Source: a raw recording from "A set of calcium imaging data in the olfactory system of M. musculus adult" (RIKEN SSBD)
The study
Two-photon GCaMP imaging in living adult mice of sensory neurons, their axon terminals in glomeruli, and mitral/tufted cells, comparing activity during nasal airflow and during odors at several dilutions.

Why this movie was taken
It is one recording of a series with odor under controlled airflow. The mouse is tracheotomized and artificially sniffed, one cycle per 0.6 s (inferred). GCaMP3 reports calcium in olfactory bulb mitral/tufted cells (dendrites in glomeruli, inferred). Odor: benzaldehyde 1:100 (inferred from the label) for 12 s; onset about 55 s is inferred from other trials, not recorded. Both panels show the same 509 x 24 µm strip. Top: fluorescence, gray. Bottom: dF/F against the mean of 48-53 s; black no change, red +30%, yellow +80%, white +150% or more, blue -25%, cyan -50%. Frames are 0.106 s apart, each the mean of 3 scans, covering 48.0-75.9 s of an 81 s recording. Blurred; no motion or bleaching correction, detector offset not subtracted. The recording was not selected for its content and may be uneventful.

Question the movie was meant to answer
Does mitral/tufted calcium change around the odor period, where along the strip, in which direction, and is there any rhythm related to the sniff cycle?

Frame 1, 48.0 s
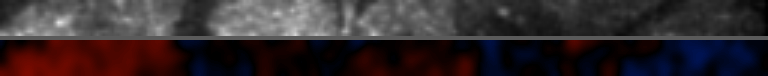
Mitral and tufted cells, the output neurons of the mouse olfactory bulb, are being filmed through GCaMP3, which brightens as calcium enters during synaptic drive and spiking. Each principal mitral or tufted cell typically sends one apical dendrite into one glomerulus, where its tuft is excited by sensory axons sharing a single odorant receptor (PMC2727791) and restrained by periglomerular and other local interneurons. The strip probably crosses several glomeruli: three broad, finely mottled domains look like packed dendritic tufts, separated by dark gaps of weakly labelled tissue or vessel. Toward the far end, beyond dimmer tissue, a dark cleft outlines one more faint, rounded domain that could be a weakly active glomerulus.

In other work, sensory neurons respond to airflow as well as odor, so sniffing alone can pace these cells. Here artificial sniffs should arrive every 0.6 s, and benzaldehyde, expected near 55 s, will test which glomeruli are excited, suppressed or left unaffected.

For now the network is in its pre-odor state, but not uniform: tufts in the first bright domain sit about 10% above their own baseline mean, the middle domains are near it, and the dim far end is a few percent below. This could be one glomerulus caught in an airflow-driven or spontaneous calcium rise, though slight tissue movement could contribute, and one frame cannot show rhythm.

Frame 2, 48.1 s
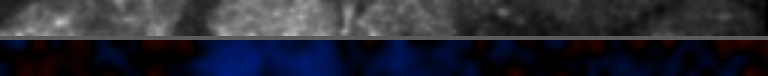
The tufts in the first domain no longer stand above baseline. Within about 0.1 s they fall from about 10% above it to near zero, while the two middle domains slip from just above baseline to roughly 5-8% below. The dim far end changes by only a few percent, hardly more than flicker.

Falling calcium after a recent input is a reasonable reading. GCaMP3 lost half its signal in about 190 ms after short spike trains in cortical slices (PMC3465963), so a partial fall of this size is possible within one step. All three bright domains dim together but from different levels, as they would if their inputs had arrived at slightly different moments; local inhibition could help end the rise. The tuft texture holds its place to within a fraction of a micrometre, so sideways movement explains little, although a small change of focus cannot be excluded. One step this short cannot show a sniff rhythm, and pre-odor changes of this size should be read cautiously.

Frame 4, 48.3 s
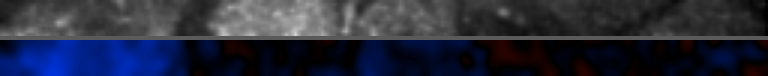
The first glomerular domain keeps losing signal in successive steps, so its tufts look like cells in the falling phase of a calcium cycle. From about 10% above baseline at the start, they pass through zero and about 8% below to roughly 14% below, a smooth run over 0.3 s, about half the inferred sniff period. The larger middle domain stays 8-11% low for about 0.2 s, then returns to near baseline within about 0.1 s. Its neighbour reaches its own low one step later and is still slightly low, and the dim far end shows only patchy flicker.

A decline that lasts several frames and follows its own course in each domain fits calcium clearing between airflow-driven inputs, and GCaMP3 could follow this partial fall. Separate timing in adjacent glomeruli is also plausible, since in other work mitral and tufted cells fire at different sniff phases. Movement is not excluded. The rhythm predicts that the first domain will rebound near 48.6 s.

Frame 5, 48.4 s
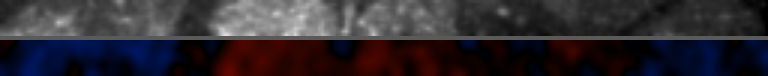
The first domain's tufts begin to recover while the two middle domains swing above baseline, as expected if a new sniff is recharging several glomeruli with calcium. The first domain climbs from roughly 14% below its mean to about 5% below. The larger middle domain continues the rise it began a frame earlier, reaching about 7% above, and its neighbour crosses from slightly below to a similar level. Airflow-activated sensory axons probably supply this drive, and GCaMP3 brightens here within 0.1 s, faster than it dimmed.

The middle tufts appear to lead the first domain, which would suit different sniff phases in different glomeruli. The far end stays within a few percent of baseline, so the whole strip is not simply brightening, but a focus shift could still contribute to changes of this size. A true 0.6 s cycle should return the first domain to its low near 48.9 s.

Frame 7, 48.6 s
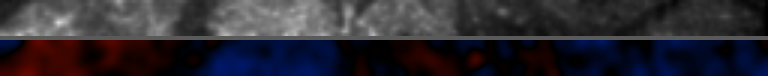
The first glomerular domain rebounds on schedule, which strengthens the case for tufts recharged with calcium once per sniff. Its tufts jump from about 5% below their mean to about 10% above within 0.1 s, then ease to about 5% above, completing roughly one cycle since their high at 48.0 s.

The larger middle domain is already on its way down, passing near baseline to about 6% below. Its neighbour peaks with the first domain, at about 9% above, and then drops to just above its mean, so these tufts peak at different moments. Different sensory input latency or local inhibition could produce such offsets. The far end stays flat to slightly low.

The middle domain loses about 13% of its baseline in 0.2 s, a partial fall that GCaMP3 could follow as calcium clears, so movement is not needed to explain it. The mouse's own breathing, separate from the artificial sniff, could still move the tissue at a similar period, and one cycle cannot distinguish them.

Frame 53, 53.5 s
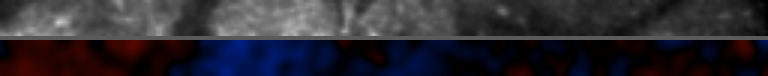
The mitral and tufted tufts are still in their airflow-paced state, with no sustained change in resting calcium about 1.5 s before the expected odor. Every cycle since the first has repeated at a period of 0.60 s, in the same order: the larger middle domain leads, its neighbour follows by about 0.05 s and the first domain by about 0.1 s. In the latest cycle the larger middle domain rises near 53.2 s and falls first, leaving the first domain still slightly high now. The first domain swings from about 13% below its mean to 15% above, within its usual cycle-to-cycle range.

Each glomerulus probably receives airflow-driven input at its own latency, with local inhibition shaping the decay. The changes stop at domain borders that move with the rhythm by less than about 0.2 µm, and the dim far end swings by only 2-3%, so sideways movement is not the main cause. Movement in depth locked to airflow could still contribute. The match to the inferred sniff clock makes independent breathing less likely but does not exclude it.

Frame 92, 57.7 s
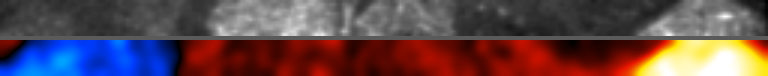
The bulb has switched into a probable odor response that began as a brief excitation of every glomerulus and then split them. At 55.1 s the far tufts start to rise, reaching about 90% above baseline within 0.2 s. By 55.3-55.5 s the first domain is up about 45%, the larger middle domain about 60% and its neighbour about 90%, while a small dome beside the far glomerulus flares to about 75% and fades within a second. The first benzaldehyde sniff probably drove sensory axons broadly.

The first domain's tufts then collapse, crossing baseline by 55.8 s and settling about 25% below it, with their rhythm nearly gone. Since they were excited first, a purely inhibitory action of the odor on their receptors is unlikely. Inhibition recruited by the wide response could silence them, or their sensory neurons may have desensitized or been driven into spike block.

The middle tufts keep cycling, though the neighbour's highs fade from nearly 100% to about 45%. The far glomerulus swings between roughly 65% and 135% above baseline, and its troughs, as at 57.4 s, fall near the middle tufts' peaks. This near-opposite phase is consistent with timing carrying odor information, as proposed in other work. Losing one domain's rhythm while its neighbours keep theirs argues against movement as the main cause.

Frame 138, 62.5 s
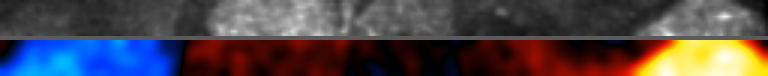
Benzaldehyde's probable effect has become a sustained state: more than seven seconds after the onset burst, excitation and suppression remain in the same glomeruli. The far tufts still cycle, but even at their 62.2-62.3 s low they stay roughly 50-60% above baseline, so calcium or GCaMP3 signal carries over between sniffs. Their highs have slipped gradually from about 125% to 110% above baseline since 57.7 s, perhaps from sensory adaptation; bleaching could contribute.

The first domain has deepened slightly to about 30% below baseline, with almost no pulse across the cycle. This is deeper than its pre-odor lows, as expected if each airflow pulse once left residual calcium and that drive is now blocked or withdrawn. Sustained inhibition or sensory neurons held in a desensitized or blocked state both still fit.

The larger middle domain climbs from near baseline at 62.0 s to almost 50% above at 62.2 s, then falls over 0.3 s. Its neighbour now reaches only about 20-25%, half its high near 57.4 s, so its odor-driven component has adapted more. Both crest while the far glomerulus is low, so the near-opposite phase has persisted, with sniff input still reaching these tufts.

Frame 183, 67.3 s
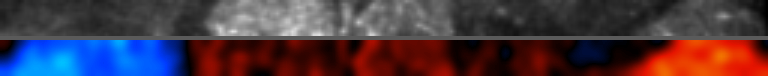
The strongly driven far glomerulus appears to be losing its benzaldehyde input, close to the expected odor end at 67 s. Its tufts were still about 100% above baseline at their 66.7 s high, having drifted only slowly down from about 110% at 62.5 s, which suits mild adaptation or bleaching. They then fall to just under 40% above by 67.3 s, a point in the sniff cycle where they were previously high again. The missing rebound suggests that this sniff brought little odor drive, leaving residual calcium and slow GCaMP3 decay; one weak or delayed cycle is still possible.

Airflow has not stopped, because the larger middle domain still climbs to about 40% above baseline at 67.0 s and its neighbour crests about 0.1 s later.

The first domain remains about 30% below baseline and misses its expected airflow peak. Its suppression therefore outlasts the start of the far glomerulus's decline, perhaps through lingering inhibition, residual odor at its receptors, or sensory neurons that have not yet recovered.

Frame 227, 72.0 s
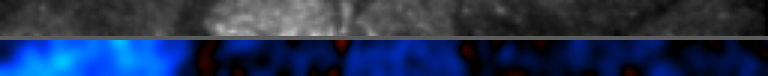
The far glomerulus has shut off its response through a short fading tail. After the collapse at 67.3 s its tufts still pulse near 67.9, 68.6 and 69.2 s, each time weaker, at about 31%, 27% and 18% above baseline, and by 72.0 s they only flicker within a few percent of their pre-odor mean. The pulses about one sniff apart suggest that residual odor was still being drawn past the receptors, rather than leftover calcium merely clearing.

The first domain has not recovered. Its tufts dip to about 33% below baseline and remain there with almost no pulse. Continuing inhibition driven by the far glomerulus is now an unlikely explanation, since that glomerulus is quiet. Benzaldehyde lingering at this domain's receptors, or sensory neurons slow to recover, would fit better; inhibition from unseen glomeruli remains possible.

The middle pair drops below baseline after odor. The larger one pulses at about half its pre-odor size near 69 s, then regains some swing, moving from 15-18% below at 71.5-71.6 s to near baseline at 71.8-71.9 s, while its neighbour stays roughly 10-17% below. Their high odor-period peaks therefore probably included odor-driven excitation, now followed by adaptation or inhibition. Bleaching could add to this slight deficit, but the far domain's return to baseline argues against a uniform loss.

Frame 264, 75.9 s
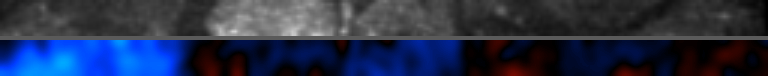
The two middle glomeruli are regaining their airflow rhythm, and the first begins a slow, partial return about nine seconds after the expected odor end. The larger middle domain's tufts jump from about 12% below their mean to slightly above within 0.1 s at 75.4 s, sink to about 15% below by 75.8 s, then rise again, a swing close to its pre-odor size. The neighbour is still weaker than before odor but again trails by about 0.06 s. Fast charging and slower clearance fit one input burst per sniff.

The first domain is still about 28% below baseline, but it has crept up from about 32%, and since about 73.6 s it shows a faint pulse of a few percent that lags the larger middle domain by about 0.1 s, as it did before odor. Airflow input is therefore starting to reach these tufts again. A gradual return fits sensory neurons recovering slowly or inhibition wearing off. Lingering benzaldehyde would have to suppress this domain at levels too low to strongly excite the far glomerulus.

The far tufts rise by only a few percent when the middle ones are low. They did the same before odor, so this is probably a weak airflow rhythm at their own phase rather than leftover odor drive.

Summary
Sensory axons excite mitral and tufted tufts within glomeruli, and local interneurons shape the result; GCaMP3 reports the calcium. Before odor (48-55 s), airflow probably recharged the first and two middle glomeruli once per 0.60 s sniff, with the larger middle one leading its neighbour by about 0.05 s and the first domain by about 0.1 s. The far glomerulus pulsed by only 2-3%.

At 55.1 s the far tufts switched on within about 0.2 s, and by 55.5 s every domain had flared: the first by about 45%, the larger middle one by 60%, its neighbour by 90-100%. The glomeruli then diverged. The far one pulsed for 19 cycles, its average highs slipping from about 135% to 100% above baseline. The first fell through baseline by 55.8 s to about 30% below and almost lost its rhythm. The larger middle one kept cycling to about 45% above, while its neighbour adapted toward 20-25%.

Far drive collapsed near 67 s, leaving three weakening pulses until 69.2 s that suggest a fading tail of odor. The middle pair dipped below baseline and largely regained its rhythm by 75.9 s. The first glomerulus stayed about 28% low, with only a faint pulse returning from about 73.6 s.

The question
Largely yes. Calcium changes strongly around the expected odor period: a brief excitation everywhere at 55.1-55.5 s, then opposite directions in different glomeruli. The far one stays excited until about 67 s, the first is suppressed from 55.8 s to the end, and the middle pair is raised on top of its rhythm. The 0.60 s rhythm is clear in the first and middle glomeruli before odor, in the far and middle ones during it, and in the middle ones afterward.

The match to sniffing is only partly answered, because no airflow or odor trace was recorded. Three repeat recordings of the same field show the same burst, suppression and phase offset, so these are not accidents of one trial, but without a blank the changes cannot be assigned firmly to benzaldehyde. Sideways movement is too small to explain the swings; movement in depth may still add to them. The uncorrected detector offset makes percentages approximate.

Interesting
1. The first glomerulus is excited by the first odor sniff, then silenced within about half a second, and is still low nine seconds after odor. In all four recordings it begins at a similar brightness with a full pulse, so bleaching or damage is unlikely and it recovers between trials. Desensitized or blocked sensory neurons would explain both the early burst and the slow return; persistent inhibition remains possible. In other work strong lateral inhibition comes from only a few glomeruli (PMC6367436). I am confident of the sequence, not the cause. Imaging its sensory axons, blocking GABA receptors locally and following recovery for longer, with blank trials, would separate these.

2. The far and middle glomeruli peak nearly half a sniff apart during odor, about 0.28 s of 0.60 s, in all four recordings. The far one's faint pre-odor pulse has a roughly similar phase, so the offset may partly be its own input latency rather than a code for this odor. Confidence is high for the offset, low for its meaning. Changing sniff period and concentration while recording airflow would test whether it is a fixed delay or a fixed phase.

3. The far glomerulus responds strongly to odor but hardly to airflow, while its neighbours respond to airflow. In other work airflow drives sensory axons in about half of glomeruli (PMC13116878). Receptors or sensory neurons may differ in mechanical sensitivity, or inhibition may hide the far input. Confidence is high for the difference, low for the cause. Clean-air flow steps with sensory-axon imaging would test it.

